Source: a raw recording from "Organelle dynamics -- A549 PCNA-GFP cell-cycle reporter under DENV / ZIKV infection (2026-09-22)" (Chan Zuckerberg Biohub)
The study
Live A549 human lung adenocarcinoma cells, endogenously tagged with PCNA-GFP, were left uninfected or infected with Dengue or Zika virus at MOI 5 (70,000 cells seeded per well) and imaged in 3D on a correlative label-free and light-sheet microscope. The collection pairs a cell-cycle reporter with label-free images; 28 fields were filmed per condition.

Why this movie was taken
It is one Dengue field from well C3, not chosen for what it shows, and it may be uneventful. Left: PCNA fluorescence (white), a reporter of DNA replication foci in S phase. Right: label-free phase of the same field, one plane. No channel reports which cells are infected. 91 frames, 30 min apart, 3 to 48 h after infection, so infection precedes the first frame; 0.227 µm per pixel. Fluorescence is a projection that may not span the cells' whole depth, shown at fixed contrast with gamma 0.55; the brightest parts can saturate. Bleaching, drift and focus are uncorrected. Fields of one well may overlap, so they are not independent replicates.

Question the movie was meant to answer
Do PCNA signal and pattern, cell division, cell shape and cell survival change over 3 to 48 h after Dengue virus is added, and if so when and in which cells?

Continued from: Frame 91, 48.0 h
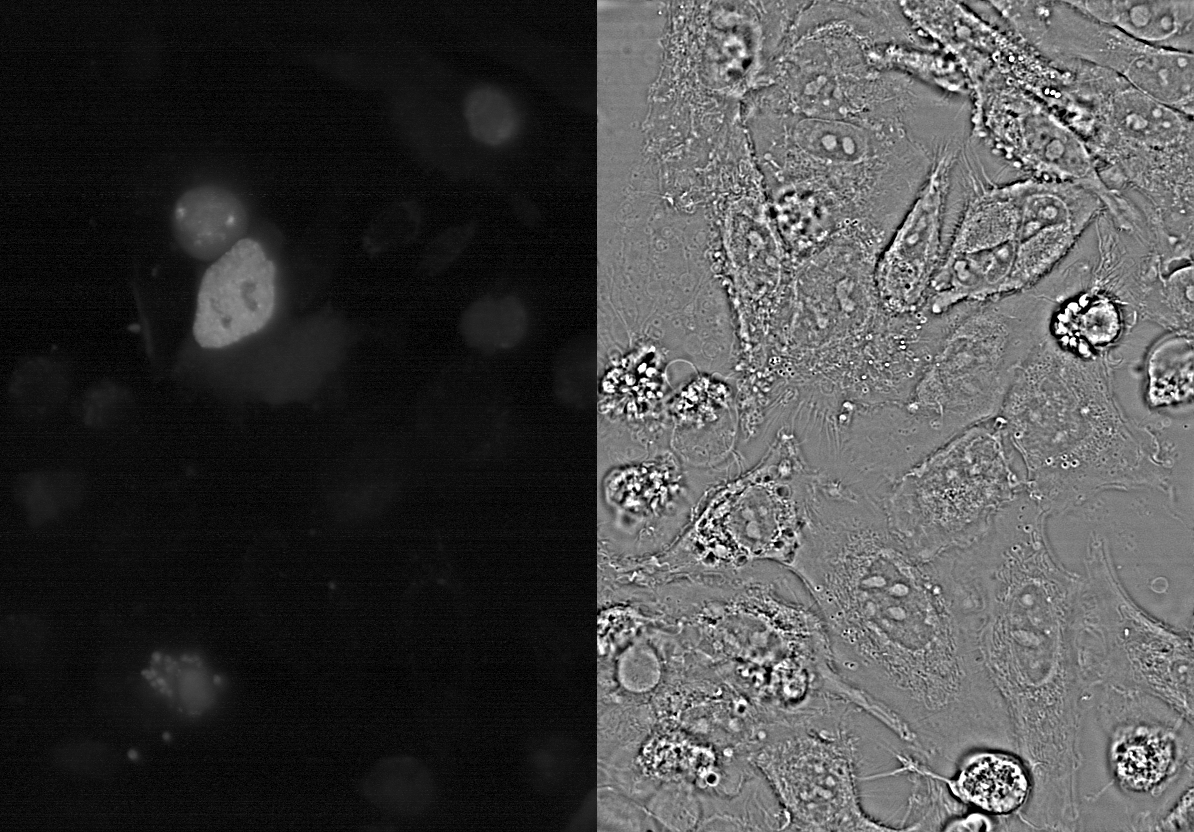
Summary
PCNA marks the cell cycle in a few labelled A549 cells: smooth in G1 or G2, in foci when clamped to replicating DNA. Early on, the culture crawled and divided. Two neighbouring labelled cells, probably sisters, entered S phase by 7.0 and 8.5 h. The upper finished by 17.0 h and the lower by about 20 h, so replication took roughly 10–12 h. A labelled cell at the lower edge, probably newborn at about 14.5–15 h, gained foci at 21.0 h but lost them by 24.5 h, as if S phase were aborted. At 21.5 h the upper cell and a lone labelled cell, which had never visibly entered S phase, collapsed and blebbed, probably by apoptosis. An unlabelled cell followed by 23.5 h. Deaths multiplied from about 33 h, including the lower-edge cell, and corpses persisted, some ballooning as in secondary necrosis. Vacuoles filled several cells from about 29 h, then cleared in those that could be followed. Unlabelled cells still completed mitosis, clearly until about 36 h and possibly at 47–48 h. The surviving sister kept nearly smooth PCNA, undivided, to 48.0 h, consistent with G2 arrest, while its PCNA signal fell by over 40%. Many unlabelled cells remained flat and intact.

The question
Partly. PCNA pattern changed with S-phase entry and exit (15.0 h shows foci; 23.0 h shows the survivor smooth and the lower-edge nucleus in foci) and dispersed or fragmented in dying cells. Division became harder to find after 36.5 h; one labelled cell stayed undivided for about 28 h after S phase (34.5 and 48.0 h). Dying cells rounded and blebbed from 21.5 h (23.0 h), and deaths became frequent after 33 h (34.5 and 48.0 h), in labelled and unlabelled cells. Uninfected fields differ: ten cells there took 11.5–16 h over S phase, two divided 2–3 h after it, and persistent refractile bodies ended at 2–3 per field, against 11 here and 4 in another Dengue field of this well. That count can include granular living cells. Because those fields share the imaging schedule, light alone is a weaker explanation. In other work, Dengue at MOI 5 killed about 16% of A549 cells in 48 h (PMC3817122). Dengue is therefore the leading suspect, but infection status is unknown, labelled cells are few, and each condition was checked in a single well.

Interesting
1. The probable sisters diverged: one died about 4 h after S phase, the other stayed undivided with an intact nucleus. They may differ in viral load or DNA damage. I am confident of the fates, but not of sisterhood or cause. Stain afterwards for Dengue NS3 or dsRNA, γH2AX, p21 and cyclin B1, and measure DNA content to separate G2 from a tetraploid G1.

2. Replication may end early here. The pair's S phases were shorter than those of the uninfected cells and lacked their strongly contrasted last foci, and the lower-edge cell's foci lasted only about 3 h. I am confident of the timings, but three cells cannot show a viral effect. Pulse with EdU and time many PCNA-labelled cells in infected and uninfected wells.

3. Corpses ballooned at different delays: about 12 h after collapse in the lone cell, 8 h in the body near the lower corner and 5 h in the lower-edge cell. Membrane breakdown may differ between cells, for instance through gasdermin E, which caspase-3 cleaves to drive secondary necrosis (PMC5216131). I am confident of the timing, but three cells prove little. Add a caspase-3 reporter and a membrane-impermeant DNA dye, with and without a caspase inhibitor.

